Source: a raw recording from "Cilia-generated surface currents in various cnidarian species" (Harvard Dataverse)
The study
The authors filmed live cnidarians of many groups (corals, anemones, octocorals, hydrozoans, jellyfish and others) after applying a concentrated suspension of fluorescent beads, to trace any water movement along the body surface. There are usually three specimens or colonies per species, with no recorded treatments or controls.

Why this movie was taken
It is one recording of this survey, colony #3 of Tubastraea coccinea, a colonial stony coral with polyps in tubular skeletal cups. Beads are 63-75 µm; when they were applied is not recorded. It is a magnified single-view colour video under red fluorescence lighting. Beads are bright dots, clumps or clouds, or discs when out of focus. Neither cilia nor tissue is recorded as labelled; tints depend on lighting. Orientation is unknown, and other objects may be substrate, dish or tools. The black border is the edge of the optics. Scale about 17 µm/pixel (inferred). The 300 frames, 0.1001 s apart, cover 20.0-49.9 s of a 60 s video, with one frame in three kept and the image shrunk 4.5 times. Beads can also move by sinking, leftover flow or animal movement, and can stick in mucus; whole-view shifts and focus or brightness changes may come from the camera.

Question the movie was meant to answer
Do beads move along the surface of this coral, and if so, where, in which direction and how fast?

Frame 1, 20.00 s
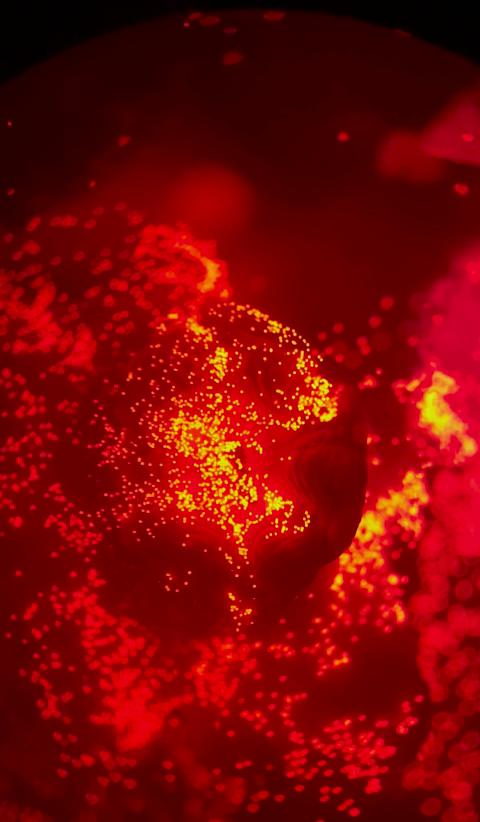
This is a colony of *Tubastraea coccinea*, a stony coral without algal symbionts that lives by capturing plankton [PMC7042732]. Each polyp sits in a skeletal cup, with a mouth on an oral disc ringed by tentacles, and living tissue links neighbouring polyps. Coral epidermis generally carries beating cilia and mucus-secreting cells. In other corals, cilia drive water and mucus over the surface, moving food toward the mouth or sediment off the tissue, and stirring the layer through which oxygen and wastes are exchanged [PMC7200650]. The beads test whether this colony does the same, and along which paths.

At this moment one rounded, lobed body, probably a polyp with its tentacles largely withdrawn, carries a dense patch of sharply focused beads across its centre, with more along one edge. Within the patch is a small, dark, elongated gap, probably the mouth. A neighbouring smooth lobe is almost bare. That uneven load could mean ciliary clearing or gathering, mucus trapping, or simply where the suspension landed. Beads also lie in clumps at other depths around the polyp. A single frame cannot show which are stuck and which are drifting; coordinated bead movement relative to the tissue would be the evidence for ciliary flow.

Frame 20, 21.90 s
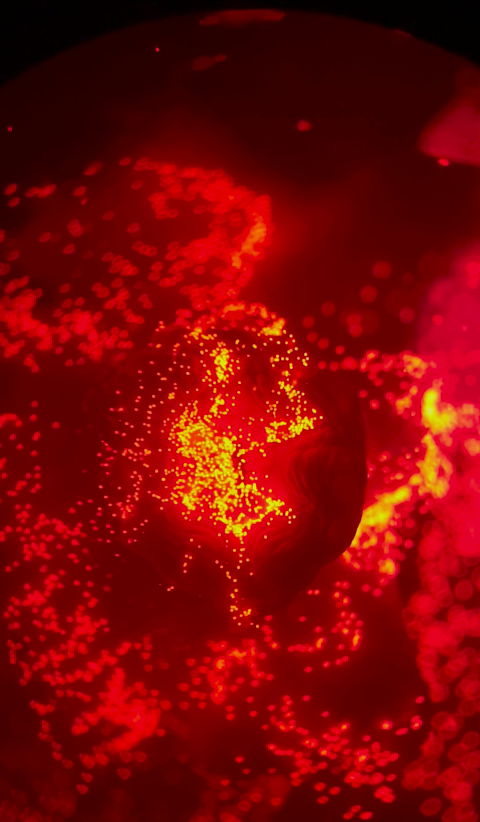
Beads are now moving along this polyp in a way that suits cilia-driven flow. On both sides of the smooth bare lobe, beads draw about 0.4 mm toward the central patch (roughly 0.2 mm/s), while the lobe's margin and the lowest line of beads barely move. That rules out a simple camera shift. Slow contraction of the bead-bearing tissue could add to this convergence. I see no swallowing.

Farther out the movement is mostly away from the polyp. On the flank opposite the bare lobe, a broad field of beads streams outward at about 0.35 mm/s, so inward transport is confined to the oral face and a dividing line lies near the polyp's edge. On another side, a defocused bead sheet advances steadily outward, its bright front covering about 1.1 mm (near 0.6 mm/s). Either a bead-laden cloud is being carried off the surface, or neighbouring tissue is expanding beneath attached beads; defocus prevents a choice. Two large blurred clumps cross the open water at some 2-3 mm/s, probably in leftover or larger-scale flow.

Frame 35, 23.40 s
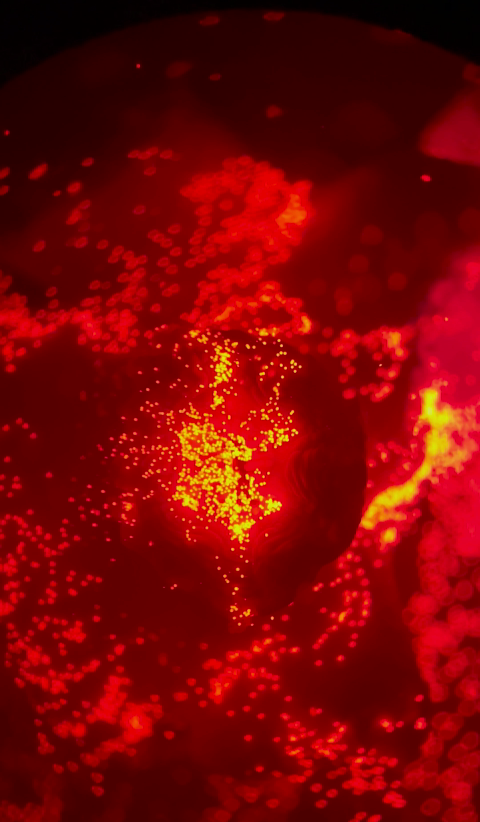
Inward and outward transport now coexist on the polyp, which fits cilia driving surface water along separate paths. Beads bordering the bare lobe keep drawing toward the central patch at about 0.2 mm/s, narrowing the gap there, while the lower tail and the lobe's margin hold still. Right beside the dark slit that is probably the mouth, however, most beads run outward, at a typical 0.07 mm/s. The patch is therefore where incoming beads meet water leaving the mouth region, rather than a simple path into the mouth.

Around the polyp, beads leave its far rim and blur as they go, stretching into an open loop at about 0.4 mm/s; the neighbouring sheet advances at about 0.5 mm/s, and the field on the opposite flank still streams outward at nearly 0.4 mm/s. Beads beside the bare lobe stream along its outer margin toward neighbouring tissue, while open-water beads drift opposite to the sheet. These opposing directions hint at a recirculating eddy. Cilia create such vortices in other corals [PMC7200650], but leftover flow could contribute. Because the sheet deforms and bunches as it travels, a water-borne bead mass is now likelier than expanding tissue.

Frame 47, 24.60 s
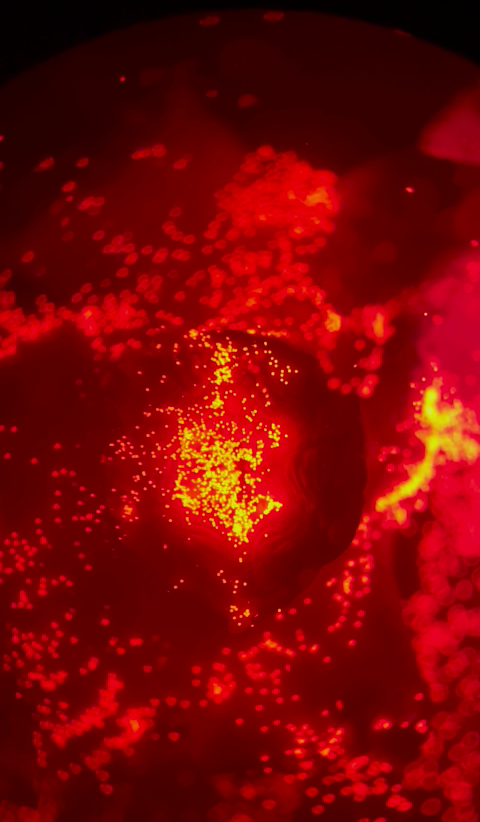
Surface water still seems to be following separate paths, and beyond the polyp's far rim two of them are approaching each other in this view. The open loop's leading clump slides along the rim at about 0.4 mm/s, while a smaller bead group from beside the neighbouring tissue approaches at a similar speed, so their gap roughly halves. The second group is more blurred, so the two probably ride at different depths and may cross rather than collide. Ciliary currents could create such stacked layers, but leftover flow remains possible. The defocused sheet keeps pace at nearly 0.5 mm/s, while isolated open-water beads drift the opposite way at about 0.3 mm/s, still consistent with recirculation.

On the polyp, beads from the surrounding oral face edge inward, while those next to the mouth slit run outward at about 0.1 mm/s. The central patch becomes slightly more compact between these two movements. The upper streak keeps its place and the lower tail stays put, probably held by mucus or lying in slow water. Nothing shows ingestion.

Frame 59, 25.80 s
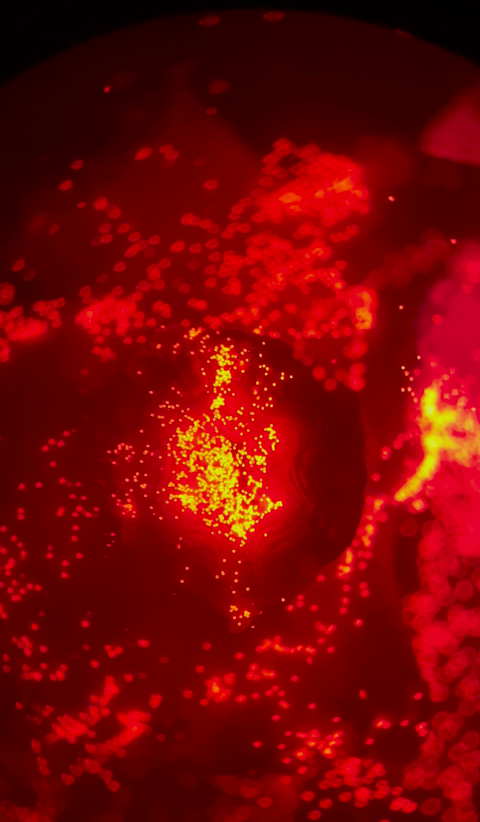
The two bead streams beyond the polyp's far rim now cross at different depths. The loop's leading clump keeps sliding along the rim at nearly 0.5 mm/s, while the opposing clump turns outward and comes to overlie it in the view. The opposing clump is much more blurred and neither is deflected, so water passes in separate layers here rather than meeting and mixing. A strongly defocused bead band reaches from this crossing toward the neighbouring tissue, at yet another depth.

The outer bead sheet still advances at nearly 0.5 mm/s, and isolated open-water beads run the opposite way at about 0.3 mm/s, so the recirculation persists. On the neighbouring tissue, the dense bead strand draws in its lower tip by roughly 0.4 mm while its upper end stays put. Ciliary transport or a shortening mucus thread could do this.

On the polyp, the central patch keeps its outline although its beads keep moving. Beads beside the mouth slit run outward at about 0.08 mm/s and beads farther out still move in at a similar speed, so the steady outline reflects a balance of flows, not stillness. There is no sign of swallowing.

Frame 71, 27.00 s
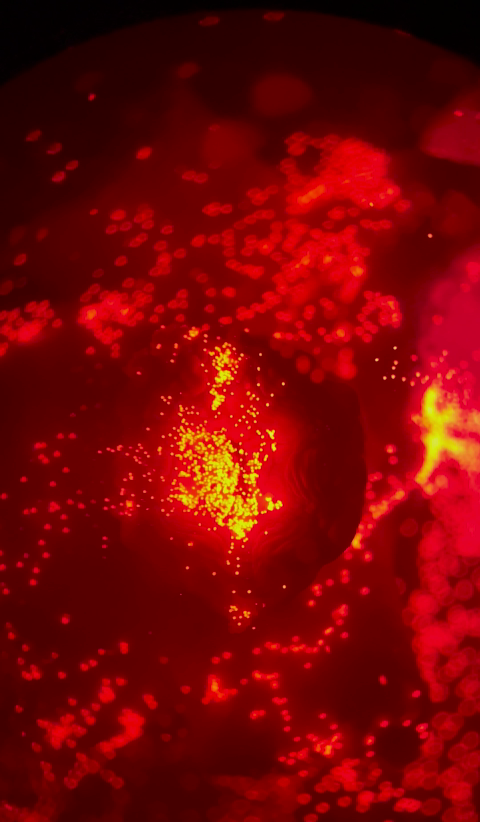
The overlapping clumps beyond the polyp's far rim come apart again, each still on its own course. The blurred one carries on outward into the area of the sheet at about 0.35 mm/s, while the sharper one continues along the rim at nearly 0.4 mm/s. Mucus therefore never bound them; they rode crossing currents at different depths.

Other beads show the same layering. The blurred sheet still advances at about 0.4 mm/s, while sharply focused beads cross it in the opposite direction at 0.3-0.4 mm/s, and others leave the neighbouring tissue toward the polyp. This shear supports recirculation between layers, possibly driven by cilia. Two large defocused masses travel with this return flow at roughly 1.5 mm/s, so larger-scale leftover flow may contribute.

The strand on the neighbouring tissue shortens by another 0.5 mm, and the bead chain from the bare lobe's margin follows it, as expected from a ciliary stream or a mucus thread being drawn in. On the polyp, beads still spread from the mouth slit at about 0.08 mm/s while others arrive from outside, so the patch circulates within a nearly fixed outline. No swallowing is visible.

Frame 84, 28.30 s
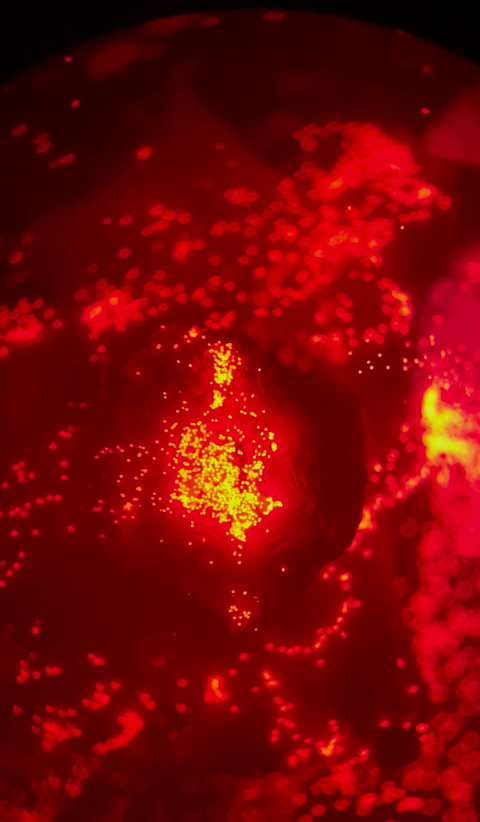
The flow away from the polyp is now stretching the bead sheet rather than carrying it along as one mass. Its leading tip advances at nearly 0.5 mm/s, its middle at about 0.25-0.3 mm/s, and its trailing edge at little more than 0.1 mm/s. Such a gradient argues further for water-borne beads, possibly with mucus holding some together. The loop's leading clump slows to about 0.15 mm/s and spreads into an arc beside the neighbouring tissue, perhaps entering slower water there or being turned by the opposing stream.

That return stream persists: sharply focused beads still run against the sheet at 0.3-0.4 mm/s, supporting shear between depths. Two large defocused masses pass overhead at about 2 mm/s, so leftover flow cannot be excluded.

On the neighbouring tissue, the strand draws its lower tip up by another 0.4 mm or so and becomes compact, while beads behind it form a narrow file. This fits a mucus thread being hauled in by cilia, or a confined surface current. On the polyp, beads next to the mouth slit keep running outward at about 0.1 mm/s, and the inflow toward the patch weakens to about half its earlier speed. No swallowing is visible.

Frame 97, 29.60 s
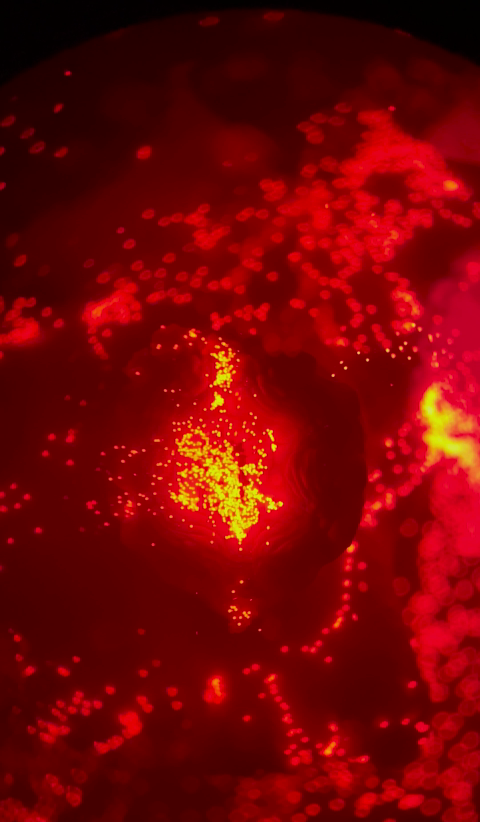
The current leaving the polyp is now pulling the bead sheet apart. Its leading clump advances at about 0.4 mm/s and its upper edge moves more slowly, while a rounded bead-free gap widens behind the front. The loop's old leading clump, beside the neighbouring tissue, has almost stalled (below 0.1 mm/s), probably in slow water near that surface or where opposing currents pass.

The return stream is strengthening in bead supply rather than in speed. More sharply focused beads lift off near the neighbouring tissue and head toward the polyp's far rim at about 0.3 mm/s, and others cross the sheet at 0.3-0.4 mm/s. That continued supply fits a sustained ciliary circulation, although leftover flow is not excluded.

The compact strand stops shortening, while the file behind it still follows the bare lobe's margin at 0.3-0.4 mm/s. This favours a surface current over simple hauling by the strand. On the polyp, nearly all beads beside the mouth slit now run outward, at about 0.11 mm/s, and the patch's lower part tightens as they pile up there. Water is leaving the mouth region, whether from the mouth itself or by turning over above it; no bead is visibly swallowed.

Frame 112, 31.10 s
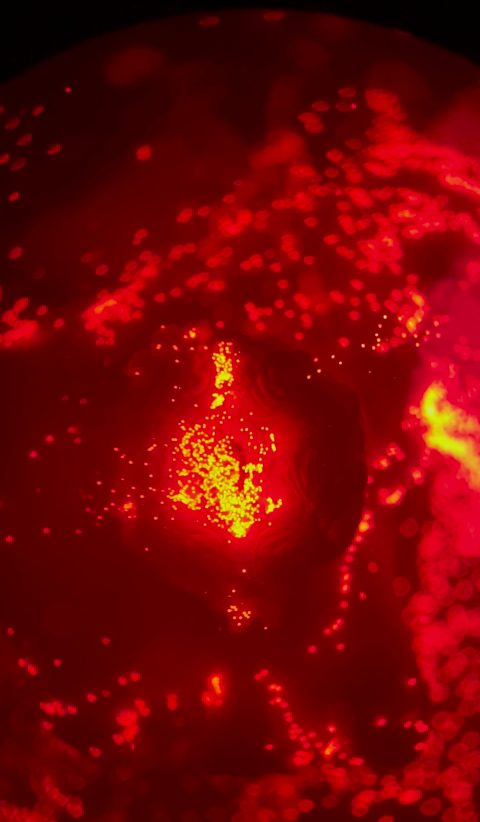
The outward current is drawing the bead sheet into filaments. The sheet's rounded bead-free gap flattens into a long slit, and its leading clump stretches into a streak as it leaves view at roughly 0.3 mm/s. Stretching along the flow and narrowing across it fits water accelerating locally, or mucus-linked beads being pulled out, better than tissue expanding.

Sharply focused beads still leave the neighbouring tissue and run toward the polyp's far rim at about 0.3 mm/s. The clump stalled beside that tissue stays put, so moving and nearly still layers lie close together, as expected where cilia drive water past sheltered or mucus-held particles. A large defocused mass crosses the open water at about 1.7 mm/s, several times faster, so it probably rides a broader leftover current.

Along the bare lobe's margin, the file keeps advancing at 0.3-0.4 mm/s, its last beads closing up behind the others, which supports a confined surface current. On the polyp, the upper streak keeps its place, but the central patch stays in motion: beads spread from the mouth slit at about 0.08 mm/s and many turn back short of the patch edge, as in small eddies. No swallowing is visible.

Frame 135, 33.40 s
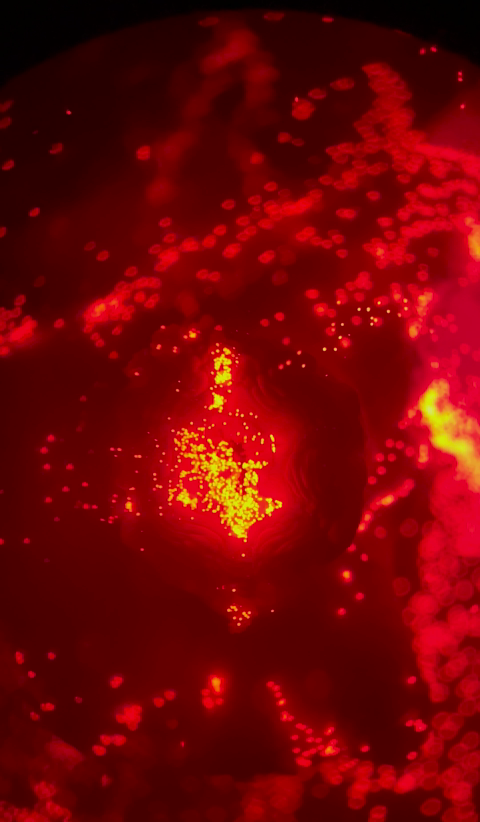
The outward surface current is still drawing the bead sheet out, apparently against a slow tail. Beads nearest the polyp's far rim run toward the neighbouring tissue at about 0.5 mm/s and the clumped middle at about 0.4, while the trailing clump creeps at under 0.1. The clump has become an elongated streak, leaving sparser water behind. The tail may be held by mucus or sit in slow water.

In-focus beads still return from the neighbouring tissue at about 0.3 mm/s, so the counterflow has lasted many seconds, as continuously beating cilia would produce. Farther out, a very blurred hairpin moves away from the polyp, bend first, at about 0.9 mm/s. It is probably a bead-laden mucus strand or a jet carried by broader flow.

The file along the bare lobe's margin breaks into a compact streak and a few stragglers, which still follow it at roughly 0.3-0.4 mm/s. The route thus persists while its bead supply thins. On the polyp, a lone bead nears the patch at about 0.13 mm/s, but this inflow is now sparse. Close to the mouth slit, outward movement at about 0.1 mm/s dominates, so the patch is being turned over from within. No swallowing is visible.

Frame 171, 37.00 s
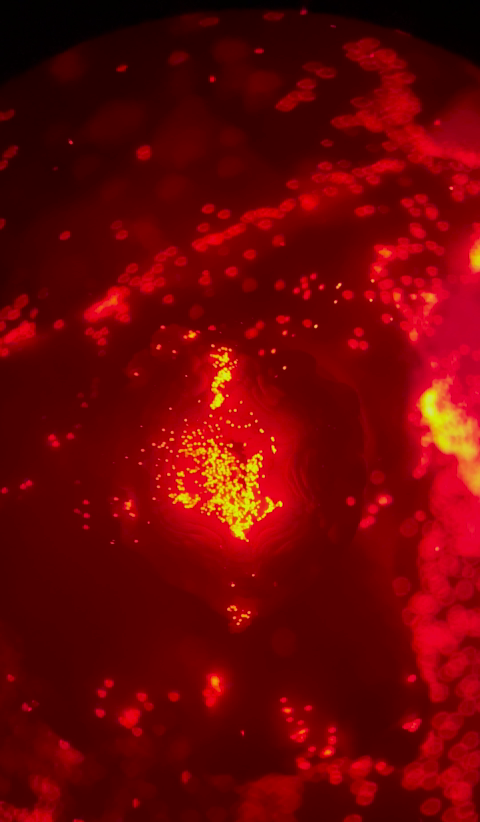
The current beyond the polyp's far rim has narrowed into a persistent lane toward the neighbouring tissue. It gathers the bead sheet into a nearly single file that travels about 1.6 mm at a steady 0.45 mm/s, passing clumps that stay almost fixed near that tissue and at the tail. Mucus or slow water probably holds these clumps, while the moving beads ride a confined flow. The very blurred hairpin has faded and left.

The return stream holds at roughly 0.25-0.35 mm/s. Several of its sharply focused beads blur as they near the far rim, suggesting that this flow also changes depth, as recirculation would require.

Along the bare lobe's margin, the last file beads run at nearly 0.4 mm/s toward the neighbouring strand, and the route empties behind them. It is running out of beads, not visibly of flow. On the polyp, beads keep coming into view beside the dark mouth slit and running outward at about 0.08 mm/s, while few vanish there. Upwelling at the mouth, or outflow from it, would produce this pattern, with the beads then recirculating over the oral face. Sustained paths favour ciliary driving, though beating cilia are not resolved.

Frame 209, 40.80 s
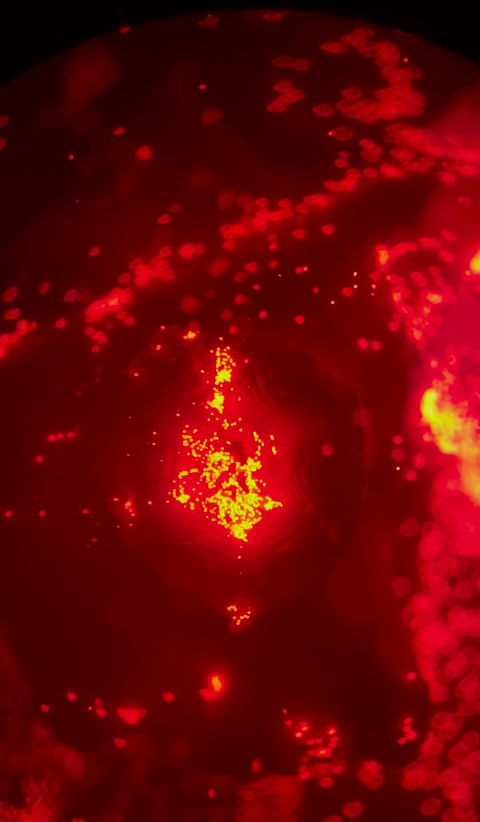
The recirculation beyond the polyp's far rim now looks connected. Beads returning from the neighbouring tissue drift toward the outbound lane at about 0.3 mm/s, blur as they approach it, and several appear to turn and run back with it. The lane holds at about 0.45 mm/s. This turnaround across depths is what an eddy driven by steadily beating surface cilia would produce, though the cilia remain unseen. A large defocused mass still crosses the open water at roughly 1.1 mm/s, so a broader drift continues and may help turn the eddy.

On the polyp, the beads sort themselves around the mouth. Scattered beads at the patch's outer edge close in, while those beside the slit keep spreading outward at about 0.09 mm/s, so the patch separates into clumps and strands with bare gaps and the dark mouth slit shows more clearly between them. In black corals, ciliary flow likewise rises at the mouth and spreads sideways into small vortices [PMC13319206]. The area covered by beads keeps shrinking, through clumping, loss or uptake, and no swallowing can be followed.

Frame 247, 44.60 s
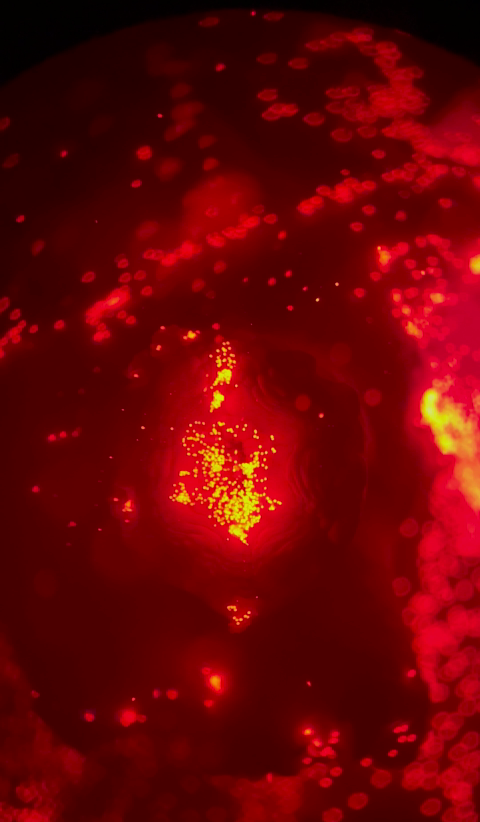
The circulation between the polyp and its neighbour keeps its opposing paths, but flow within each is uneven. In the outbound lane a leading bead group moves at nearly 0.4 mm/s and a following one at roughly 0.25, so the file splits, as loosely linked or free beads would in accelerating water. In the return stream, sharply focused beads closer to the neighbouring tissue run at about 0.33 mm/s, while one nearer the far rim makes only 0.17. They probably slow where the current prepares to turn.

A lone bead also crosses from the neighbour toward the bare lobe at about 0.5 mm/s, slowing to nearly 0.4 as it approaches, so inflow reaches the polyp's side too. Steady ciliary pumping could sustain these paths, but a defocused mass still crosses at about 1.15 mm/s against the lane, so broader flow may help drive the return.

On the polyp, individual beads leave the mouth slit at 0.1-0.15 mm/s, travel up to about 0.9 mm, then slow and turn back. The central patch keeps its outline because its beads circulate inside it, which fits small eddies over a ciliated oral disc better than slow mucus bundling or flexing tissue. No swallowing is visible.

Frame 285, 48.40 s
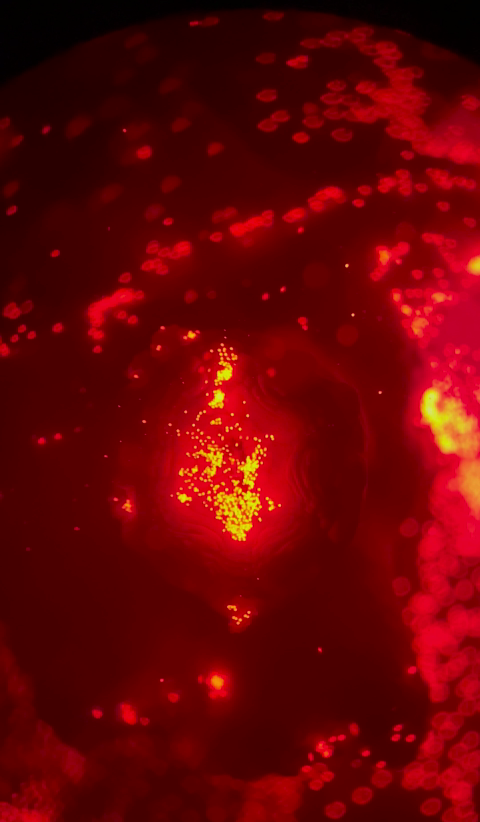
The outbound lane still runs toward the neighbouring tissue, but its bead supply is breaking into packets. The middle bead clumps advance at about 0.35-0.4 mm/s. A small group trailing them peels from the tail at nearly 0.2 mm/s, while the elongated tail clump barely moves. This fits a steady current shedding beads from a mucus-held or sheltered reservoir.

Beads on the lane's open-water side slant toward it at about 0.24 mm/s, so the lane draws in surrounding water, as expected where cilia pull fluid along a surface. The drawing-in itself is visible; its cause is inferred. Very defocused masses cross the opposite way at 1.2-1.5 mm/s on both sides of the polyp, indicating a broad layer, probably overhead, that could also help turn the eddy.

On the polyp, outflow around the mouth slit redistributes the beads: the upper patch thins, the lower clump becomes denser, and a few beads scatter toward the upper streak. Beads beside the slit still run outward, at about 0.06 mm/s, somewhat slower than before. This is spreading and recirculation around the mouth rather than gathering into it. No swallowing is visible.

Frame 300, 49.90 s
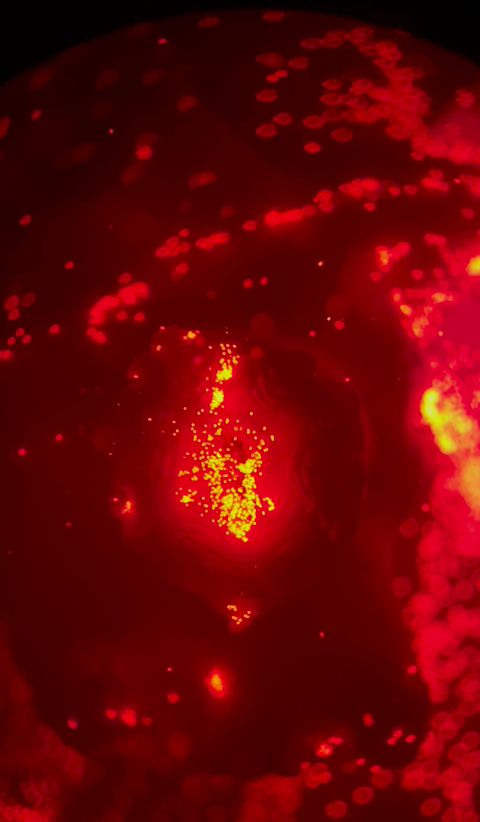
The circulation between the polyp and its neighbour persists to the end, in overlapping layers. The outbound lane carries its middle clumps toward the neighbouring tissue at about 0.43-0.46 mm/s, while its tail clump creeps. Beneath or above it, sharply focused beads return at 0.2-0.35 mm/s. Just off the polyp's rim, two beads that looked paired part: one heads for the neighbour at nearly 0.45 mm/s, the other makes barely 0.1 mm/s, and a returning bead passes both undeflected. They therefore probably ride different depths, as in sheared flow above a surface.

Another bead crosses from the neighbour onto the bare lobe's margin at about 0.45 mm/s, so inflow to this side continues. On the polyp, beads still spread from the dark mouth slit at about 0.06 mm/s and turn over within the patch, with no swallowing visible.

Sustained, opposed paths make ciliary driving plausible, but unseen cilia and broader drift leave it unproven.

